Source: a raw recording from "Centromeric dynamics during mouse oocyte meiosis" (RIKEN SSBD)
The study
A collection of confocal time-lapses of mouse oocytes in meiosis, concerning SUMO, PIAS ligases, Sgo2 and PP2A at centromeres, and centromeric cohesion.

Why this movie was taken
It is one of several recordings of oocytes expressing mNeonGreen-PIAS(dn)-Rec8f-CENP-C, a dominant-negative PIAS tethered to kinetochores. Here the Rec8 fragment is, by its name (nc), non-cleavable; sister recordings use one that is, by its name, cleavable. Left panel: fluorescence, a maximum projection of 10 planes 2.6 µm apart; green is the fusion, magenta is H2B-mCherry (chromosomes). Right panel: transmitted light, middle plane only. 161 frames about 5.86 min apart, 0 to 937.1 min; time zero is the start of the file, and the stage then is not recorded. Field 30 µm, 0.119 µm per pixel; no clock or scale bar is mentioned. Images are smoothed (gamma 0.8), with one fixed contrast per channel, so a weak channel may show mostly background. Bleaching is uncorrected. The projection hides depth, and the small field may not show the whole cell. Whole-field jumps are probably microscope re-centring. Four frames are missing and black.

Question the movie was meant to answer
In an oocyte expressing the non-cleavable version of the tether, how do the chromosomes behave over time, and where and when, if at all, is the green fusion detectable?

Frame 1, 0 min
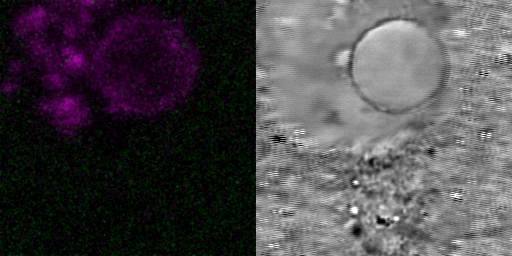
This mouse oocyte is still in prophase I arrest, with an intact germinal vesicle. In transmitted light, smooth nucleoplasm borders granular cytoplasm and holds one nucleolus about 11 µm across, with a small body against its side. H2B-mCherry shows chromatin not yet condensed into separate bivalents: a faint shell lies around the nucleolus, and brighter clumps beside it are probably chromocentres, where pericentromeric heterochromatin gathers. The nucleus runs past the edge of the field, so some chromatin may be missing.

When arrest lifts, CDK1 activity normally breaks down the nuclear envelope, chromosomes condense, and a spindle aligns the bivalents. Separase then cleaves the Rec8 cohesin on chromosome arms and homologues part. Sgo2 and PP2A protect centromeric Rec8, holding sister chromatids together until meiosis II.

The experiment brings dominant-negative PIAS to kinetochores through CENP-C, presumably to disturb SUMO ligation there. Because the Rec8 linker is, by its name, non-cleavable, separase should not release the PIAS part at anaphase I, so any interference could persist into meiosis II. That is the design's logic, not yet a result.

No mNeonGreen foci rise above the speckled background, even over the chromatin clumps. The weak signal in this channel is about twice as strong over the cytoplasm as over the nucleus, so some fusion may already be made and kept outside the nucleus, although cytoplasmic autofluorescence could look the same.

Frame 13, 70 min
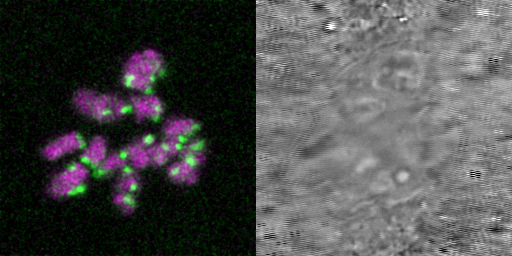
The oocyte has left prophase arrest and entered prometaphase I. The nucleolus shrinks from about 11 to 8 µm by 35 min, while smooth nucleoplasm is still bounded. By 41 min the nucleolus has dispersed and the nuclear border is no longer sharp, so germinal vesicle breakdown falls between those times, presumably driven by rising CDK1 activity. Chromatin that lay in strands and around the nucleolus compacts, its H2B-mCherry brightens, and by 70 min it has resolved into short, separate bodies, most of them probably bivalents. They form a loose cluster with no metaphase plate.

The fusion is first detectable on the chromosomes at 41 min, as small weak foci. It brightens strongly by 47 min, and the foci sharpen by 59 min. Many sit at chromosome ends, as expected for kinetochores on telocentric mouse chromosomes, so the CENP-C tether appears to work. Until 35 min the weak signal in this channel is several times stronger in cytoplasm than in nucleoplasm. Protein already made but kept out of the nucleus therefore probably reached centromeres once the envelope opened, though part of that cytoplasmic signal could be autofluorescence. Cell-cycle-regulated CENP-C binding or new synthesis could also contribute.

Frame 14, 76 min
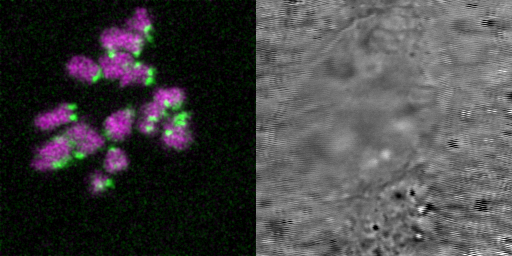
The oocyte is still in early prometaphase I, and its chromosomes are becoming easier to tell apart. They all shift together by about 3 to 4 µm, as does the surrounding cytoplasm, so most of this movement is the cell or the field moving, not spindle transport. Against that shared shift, individual bodies rearrange by only a micrometre or two: the thick upper clump resolves into separate bodies, and gaps widen in the lower part. No plate or aligned ring has formed.

The fusion remains on the chromosomes, with foci at many ends. On an elongated body at the cluster's edge, a band across one end has become two foci about 1 µm apart. These are probably the kinetochores of two homologues lying side by side in a bivalent that is not yet stretched between opposite poles; separated sister kinetochores are possible, and turning could explain the change. Spindle microtubules are probably assembling, but they are not labelled here.

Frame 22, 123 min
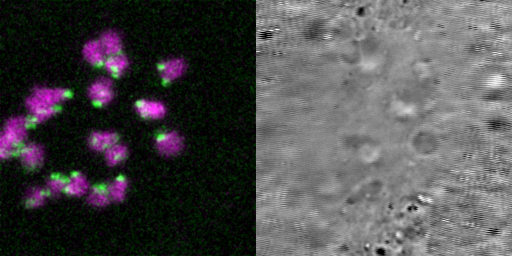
The chromosomes spread from a loose cluster into an open, ring-like arrangement during prometaphase I. The group widens from about 23 µm end to end at 76 min to nearly 30 µm at 100 to 105 min, then draws in to about 25 µm by 123 min, so an outward expansion is partly reversed. By 94 to 105 min a chromosome-free space several micrometres wide opens as a central body joins those at the edge. The upper clump sheds one body by 100 min and another, toward the interior, by 117 to 123 min. There is still no metaphase plate.

The fusion stays at chromosome ends, and around much of the group by 123 min these ends face inward, with arms outward. In other mouse oocytes, bivalents ride on the surface of a growing microtubule ball with kinetochores inward, before it becomes bipolar. Microtubules probably do the same here, pushing on arms and engaging kinetochores, though projection could exaggerate the hollow. Several bodies keep paired foci at one end, up to about 2 µm apart, so stable stretching between opposite poles is not evident.

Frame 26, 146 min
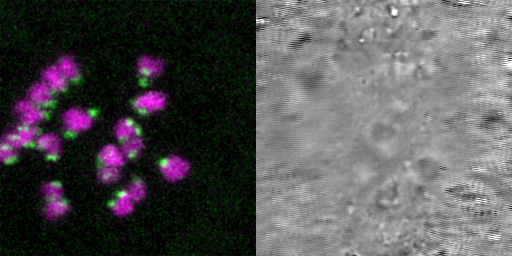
The oocyte is still in prometaphase I, and its bivalents are being redistributed within a spindle that is probably still taking shape. The upper clump sinks toward the outer group and by 146 min joins it in a slanting row about 13 µm long, with most kinetochore foci facing inward. This strengthens the idea that chromosomes ride on a microtubule mass. In other mouse oocytes they next form a belt around the elongating spindle; the row could be one side of it, but is not yet a plate.

Inside, a rounded body travels roughly 7 µm in 23 min toward the central pair while several neighbours shift little, so microtubules are probably transporting it. The small lower body also moves inward.

One bivalent pulls clear of the row by 146 min, its CENP-C-tethered foci almost 4 µm apart on nearly opposite sides. It may be an early attempt at bi-orientation, although others still carry paired foci at one end. The fusion remains at kinetochores.

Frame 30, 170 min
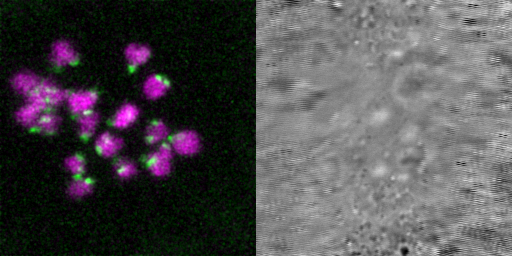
Chromosomes are still being reshuffled in prometaphase I. The slanting row does not last: its top bivalent separates by 152 min and the rest gather into a clump about 6 µm across, so it was not one side of a stable belt. The interior fills and the hollow blurs, yet the group still spans over 20 µm, with no plate.

An inner body and an edge body overlap at 152 min, then part; they probably swapped places, because the outer one now carries paired foci facing outward. Such trading of positions probably reflects motors and unstable kinetochore attachments.

The bivalent near the clump keeps its kinetochores about 3.5 µm apart until 158 min, before their foci dim, perhaps by leaving the sampled planes. A neighbour moves in beside it and shows foci at opposite ends, about 3 µm apart, by 164 min. Their axes differ, so if these are bi-orientation attempts, they do not yet share a spindle axis. The fusion stays at kinetochores.

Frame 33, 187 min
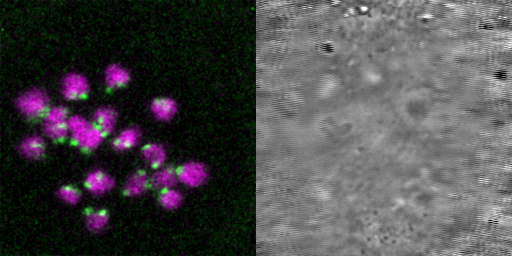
The oocyte remains in prometaphase I, still remodelling kinetochore attachments rather than settling its bivalents on a spindle equator. The tight clump from 170 min loosens by 176 min, one edge bivalent moving clear of it, and by 187 min its members form a scattered group. It was therefore a temporary crowding, not a growing plate, and the chromosomes still span about 24 µm end to end. All of them, with some cytoplasmic features, also shift together by roughly 3 µm, which is not spindle transport.

The bivalent beside the clump probably fails to bi-orient: its foci sit about 3 µm apart at opposite ends until 176 min, but by 182 min they are visible only at one end as it moves off, and by 187 min it is back against its neighbours. Such reversals suggest unstable attachments. Elsewhere, another bivalent shows foci about 2.5 µm apart at opposite ends, while the lowest keeps both facing inward.

The fusion persists at kinetochores, but prolonged reshuffling alone does not show that it disturbs them: attachment is normally slow in mouse oocytes.

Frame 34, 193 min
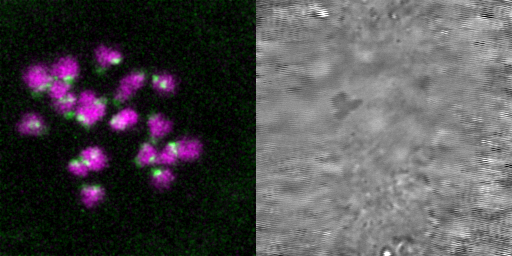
One bivalent probably breaks out of the central clump while the rest of the group stays in prometaphase I. All the chromosomes and nearby cytoplasm shift together by nearly 3 µm, so that motion is not spindle transport. Against it, the body at the clump's inner edge moves roughly 3.5 µm in under 6 min and becomes a rod about 4 µm long. Faint CENP-C-tethered signal lies near its two ends, as if homologous kinetochores were being pulled apart. This is probably a new bi-orientation attempt, although tumbling could also expose its long axis.

The bivalent that had bright foci at opposite ends at 187 min now shows only dim ones, so whether it stays stretched is unclear. Elsewhere, the small lower body comes to rest against its larger neighbour, and bodies in the upper group crowd closer. The group still spans about 23 µm end to end without a plate, so alignment is not yet coordinated between bivalents. The fusion remains at kinetochores.

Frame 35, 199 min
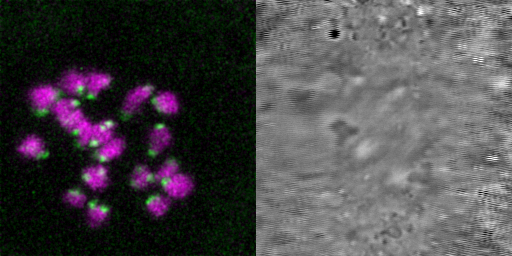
Several bivalents are probably coming under tension from opposite sides, the first hint of a shared spindle axis in this prometaphase I oocyte. The rod keeps its orientation for a second frame, with faint CENP-C-tethered signal still about 4 µm apart at its ends, which favours stretching over tumbling. A bivalent at the far edge shows clear foci at opposite ends, about 3 µm apart. It is probably the one whose foci had dimmed, so they may only have left the sampled planes. Their axes differ by only about 20 degrees, and in the central chain foci flank the chromosomes on both sides along a similar direction.

Beyond a shared shift of 2 to 3 µm, an inner body moves about 2 µm to join that chain, the uppermost bivalent closes on its neighbour, and the small lower body separates again, so its contact was transient. Other bivalents still carry paired foci on one side, and there is no plate. The fusion persists at kinetochores.

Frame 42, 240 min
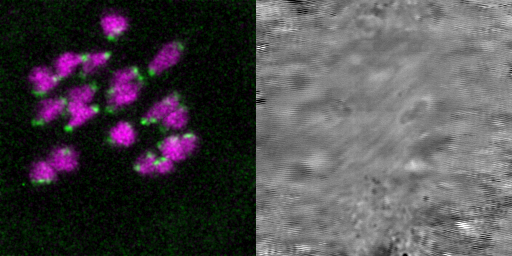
The spindle has probably become bipolar in this prometaphase I oocyte, and most of its bivalents are now being pulled along one axis. Between 211 and 228 min, bodies that pointed in various directions become elongated and nearly parallel, with CENP-C-tethered foci at opposite ends. By 240 min one is stretched about 4.7 µm between its foci. Transmitted light supports this: faint streaks run along the same direction through smooth cytoplasm, as expected of spindle fibres excluding organelles. The shared axis suspected at 199 min is thus strengthened.

The stretched bivalents stay intact, so arm cohesion and chiasmata presumably resist the pull. The tethered fusion has not prevented bi-orientation.

Bi-orientation is ahead of alignment. Many bivalents lie in a broad band across the axis, but a stretched one sits toward one pole and a pair toward the other. The uppermost bivalent still has its foci facing inward, so it probably lacks opposed attachments.

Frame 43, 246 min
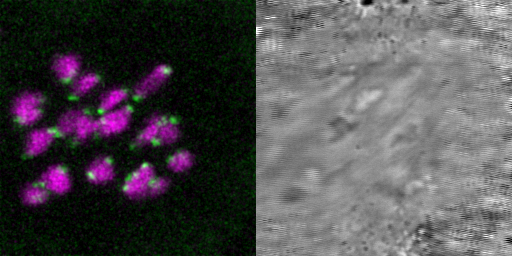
The bipolar spindle inferred at 240 min appears to be holding, and bivalents are still sorting onto it individually in prometaphase I. All of them, together with cytoplasmic features, move by about 3 µm, so that shared motion is not spindle transport. The most stretched bivalent keeps its CENP-C-tethered foci about 4.7 µm apart on the same axis, as expected if homologues stay linked under steady opposing pull. Streaks in the smooth cytoplasm still run parallel to it.

Against the shared motion, two overlapping central bivalents resolve into parallel, elongated bodies. A rounded one shifts nearly 2 µm and now shows clear foci about 2.7 µm apart along the axis, so it has probably become bi-oriented, though turning could also expose them. The isolated uppermost bivalent has left its place and probably lies further along the edge, its focus still facing inward.

The pair toward one pole remains there, so no plate has formed. The fusion persists at kinetochores.

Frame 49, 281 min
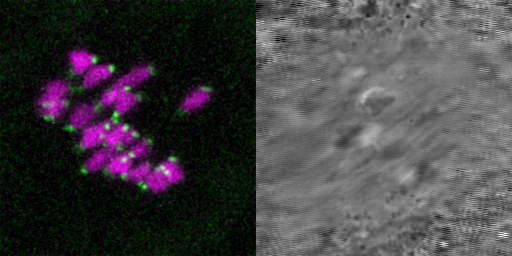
Congression is now under way: most bivalents are gathering at the equator of the bipolar spindle, taking this oocyte into late prometaphase I. The group shortens along the spindle axis mainly in one step, from about 23 to 18 µm between 246 and 252 min, then narrows slowly; a change in spindle tilt could add to the step. By 281 min it forms a slanting band about 20 µm long and mostly about 7 µm deep, roughly perpendicular to the streaks of probable spindle fibres. Within it, many bivalents lie parallel, with CENP-C-tethered foci at opposite ends, so chromosome motors and opposing kinetochore pull are probably centring them. Of the pair left toward one pole at 246 min, one stands apart until 269 min, then probably joins the band.

Another bivalent does the reverse. It is clear of its neighbour by 275 min and lies about 7 µm from the band at 281 min, brighter at its poleward end, with a faint focus opposite. Probably one pole is winning temporarily, though its attachment is uncertain. With this outlier, alignment remains incomplete. The tethered fusion persists at kinetochores and has not prevented congression.

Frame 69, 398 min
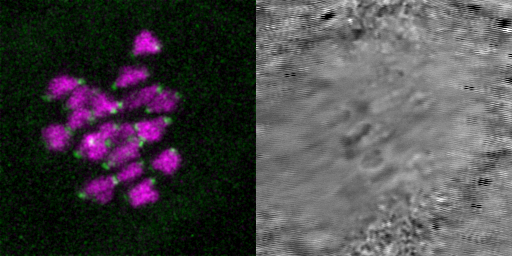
The bipolar spindle holds its bivalents under opposing pull but fails to keep them at its equator, so the congression reported at 281 min did not lead to a stable metaphase plate. The outlier is no longer isolated by 299 min, yet the band has already loosened. By 322 min centres span about 18 µm along the axis, with one body far toward a pole; the group partly gathers by 340 min, then broadens again. Another body lies toward the opposite pole at 381 min, and at 398 min the group is still about 15 µm deep.

Many bivalents remain parallel to the probable spindle fibres, and one stretches to nearly 6 µm between its CENP-C-tethered foci at 299 to 322 min without parting. Linkage therefore resists strong pull, while attachments or centring forces are probably unstable. Some edge bodies are rounder, without clear opposed foci. Disturbed SUMO signalling is a possible cause, but no control is shown. The fusion persists at kinetochores, and anaphase I has not begun.

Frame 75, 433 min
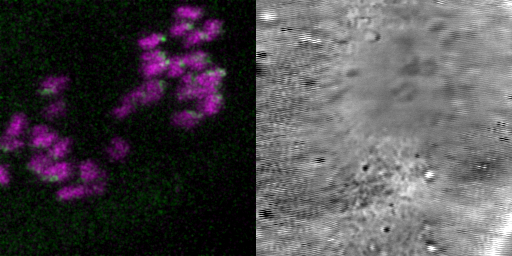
The oocyte has entered anaphase I: homologues part and travel toward opposite spindle poles. Until 422 min the bivalents are still under opposing pull, with a rounded outlier on each polar side of the main group, so anaphase begins without a tight plate. At 428 min the group opens up and elongated bodies trail along its edge. By 433 min two chromosome groups lie about 19 µm apart, centre to centre, along the former spindle axis.

So abrupt a release across the whole group implies APC/C activation and separase cleaving arm Rec8. Mouse oocytes are known to start anaphase with some misaligned chromosomes, so the outliers need not mean a checkpoint defect. One faint body lies between the groups and another trails the upper one, probably lagging.

The fusion stays on both groups, often on the poleward side. That fits a separase-resistant tether, which has not blocked homologue separation. One group reaches the field edge, so segregation accuracy cannot be judged.

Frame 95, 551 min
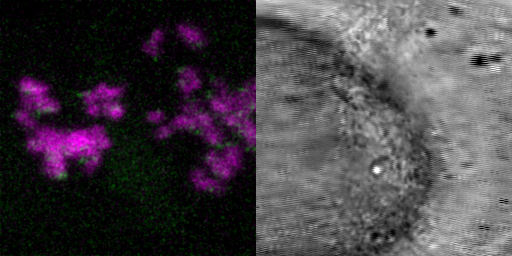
The oocyte completes chromosome separation in meiosis I and has probably pushed one homologue set into a polar body. At 439 to 445 min one set lies inside a bulge at the cell surface, and by 463 to 474 min this set, now the only one in view, sits in a rounded cell. When both sides of that cell are visible it is about 28 µm wide, far smaller than an oocyte, so it is probably the first polar body. Its chromosomes form an open ring about 13 µm across at 451 min and compact into a curved mass by 474 min.

The polar body then deforms. A cleft indents its side from about 492 min and is deep by 533 min, while its chromatin stretches past the cleft into a chain that briefly parts into two masses at 515 to 521 min. This may be an attempted division or fragmentation; it comes too long after anaphase to be a likely main furrow.

A second, dimmer set enters view from 533 min. At 551 min it lies scattered beyond the curved boundary, probably in the oocyte. No nucleus reforms, as expected, because CDK1 activity normally rises again directly into meiosis II, and no plate has formed. CENP-C-tethered foci stay distinct on the polar-body set until about 527 min and are weaker on both sets by 551 min. Loss, bleaching or depth could cause this, so tether cleavage cannot be inferred.

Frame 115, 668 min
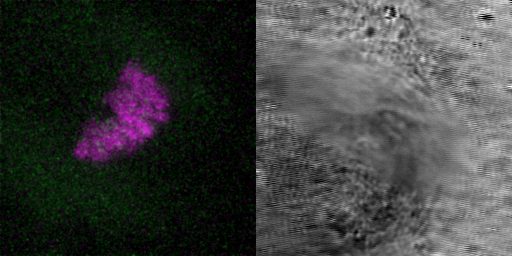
The set that was scattered at 551 min gathers into a plate-like band, so this cell has probably built a meiosis II spindle and reached or neared metaphase II arrest. Its chromosomes close up by 568 min and form a band about 17 µm long by 592 min. Smooth cytoplasm around them carries streaks running obliquely across the band, as expected of spindle fibres excluding organelles. This fits the scattered set being the oocyte's own; the compact set, which leaves view by 597 min, is probably the polar body's.

From 597 to 668 min the band stays a single mass, shortening to about 13 µm and bending, with no anaphase II split. Cytostatic factor normally holds this arrest until fertilization. Individual chromatids blur together, so intact sister cohesion cannot be confirmed.

The CENP-C-tethered fusion still shows faint foci at 568 to 592 min, but few clear ones afterwards. A weak excess of signal over the chromosomes, about 1.5 times the nearby cytoplasm, nevertheless remains. H2B-mCherry also looks dimmer than in the compact set, so fading or depth could contribute; release of the tether is not shown.

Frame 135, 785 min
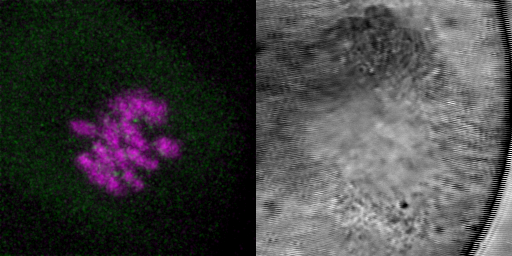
The meiosis II chromosomes do not hold the tight band seen at 668 min, although the arrest itself is not broken. Single bodies jut out at 679 to 685 min, the group closes again by 691 min, and from about 709 min it loosens steadily, so that by 744 min it has opened into separate bodies, many elongated and roughly parallel to one another, across the group's long axis. The group deepens from about 6 to 10 µm in that direction, and by 785 min a body sits apart on each side.

No two sets part, so this is not anaphase II. Unstable attachments could explain the loosening. So could weakened centromeric cohesion, because single chromatids cannot bi-orient normally, but pairs and single chromatids cannot be told apart here. Spindle fibres are hard to follow after 732 min and the smooth zone grows rounder as the cell edge enters the field, so a tilting spindle may account for much of the apparent spread.

CENP-C-tethered signal is limited to sparse specks near chromosomes and a faint cytoplasmic haze. Whether lasting PIAS interference causes the misalignment cannot be judged without a control.

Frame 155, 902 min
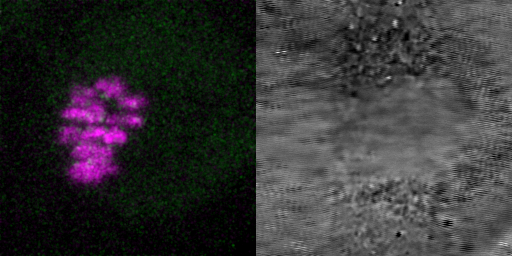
The meiosis II spindle has probably turned relative to the view, taking its chromosomes from an oblique to an end-on and then a side-on aspect. By 826 to 843 min they form a radial rosette about 14 µm across around a small central gap, arms outward, and the surrounding smooth zone is rounded, as expected when looking along a spindle. By 884 min streaks of probable spindle fibres again cross the group, which becomes a column about 13 µm long. True rearrangement into a ring and back is less likely but possible.

Tilt therefore probably exaggerated the spread reported at 785 min, but not all of it: at 902 min the column is still almost 10 µm deep at one end, with bodies set off to one side. Alignment stays imperfect, and no two sets part, so anaphase II has not begun.

Faint CENP-C-tethered foci are easier to see from 838 min, several near inner ends, when H2B-mCherry and the cytoplasmic haze brighten in the same step and H2B stays bright. Some fusion thus probably remains at kinetochores, and depth or focus contributed to its apparent loss.

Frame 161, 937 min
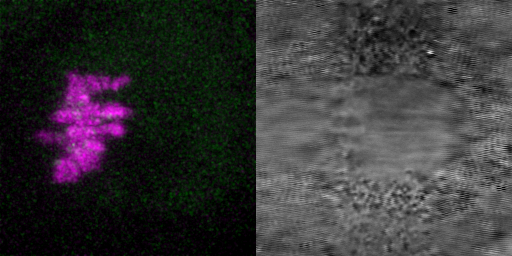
The oocyte ends the recording still in meiosis II, with a spindle that gathers most chromosomes near its equator but does not hold them all there. Streaks of probable spindle fibres keep running across the column, which stays about 13 µm long. With the side-on view now steady, the repeated excursions are harder to blame on tilt alone.

One elongated body lies about 2 µm clear of the column toward one pole at 908 min, and a second joins it by 920 min. Both regain contact with the group by 925 to 931 min, but still protrude. A dim body extends toward the opposite pole at 937 min. Unstable attachments or unequal pull probably drive these movements; pairs and single chromatids remain indistinguishable, so centromeric cohesion cannot be judged.

No two sets part, as expected under cytostatic-factor arrest. CENP-C-tethered signal over the chromosomes is faint but stays about 1.6 times the nearby cytoplasm, with specks roughly twice as strong as the background speckle. Some fusion therefore probably remains on them to the end, though how much is at kinetochores is uncertain.

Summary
The oocyte uses spindle pull, opposed by cohesin, to sort chromosomes, then releases arm cohesion to part homologues. It starts in prophase arrest with an intact germinal vesicle, which breaks down between 35 and 41 min, presumably as CDK1 activity rises. Bivalents condense by 70 min and are reshuffled for over two hours, first spreading to nearly 30 µm, probably by microtubules that are not labelled here. Between 211 and 240 min most become stretched along one axis, so the spindle has probably become bipolar. They gather at its equator by 281 min, but the band loosens by 322 min and no stable plate follows. Anaphase I separates two sets between 422 and 433 min, implying separase activation. One set enters a surface bulge by 445 min, probably the first polar body, which later deforms with a deep cleft by 533 min. The set probably belonging to the oocyte forms a plate-like meiosis II band by 592 min. From about 709 min this loosens, partly through apparent spindle tilt. At 937 min most chromosomes lie near the equator, some protrude, and anaphase II has not occurred.

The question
The movie answers this partly. Chromosome behaviour through meiosis I is clear: scattered bivalents (170 min), bi-orientation without a stable plate (240 to 422 min) and homologue separation (433 min). The fusion shows no foci until 35 min, is first detectable on chromosomes at 41 min, and forms clear foci at chromosome ends, as expected for kinetochores, through meiosis I, while slowly dimming. It remains on both sets at 433 min and is distinct on the polar-body set until about 527 min. In meiosis II it is faint, yet chromosome signal stays above the nearby cytoplasm to 937 min. Some fusion therefore probably persists, but this does not prove that the linker resists cleavage: a sister oocyte with the cleavable tether also keeps faint foci in meiosis II. Another sister, still without anaphase at its end, dims by about half as well, so bleaching or turnover may contribute. All the recordings examined carry the PIAS part, so effects of PIAS interference cannot be judged.

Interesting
Before breakdown the weak fusion-channel signal is several times stronger in cytoplasm than in nucleoplasm, and chromosomes are marked in the first frame after the nucleolus disperses. A cytoplasmic pool is probably kept out of the nucleus until then; autofluorescence and cell-cycle-regulated CENP-C binding are alternatives. The timing is fairly certain, the cause is not. Imaging uninjected oocytes, delaying breakdown with a CDK1 inhibitor, and photobleaching centromeres would help.

Bivalents bi-orient by 240 min yet do not stay centred, and anaphase I begins with outliers. Centring forces or attachments may be unstable, or this may be normal variation. The loose alignment is well supported, and sister oocytes with either tether also show outliers; any link to PIAS is a guess. Matched oocytes with tether lacking PIAS, labelled microtubules and cold-stable attachment assays would test it.

The meiosis II band loosens after about 709 min without anaphase II. Premature loss of sister cohesion or unequal pull could explain it, although tilt contributes. Confidence is moderate for misalignment and low for cause. Chromosome spreads with kinetochore counts would distinguish pairs from single chromatids.

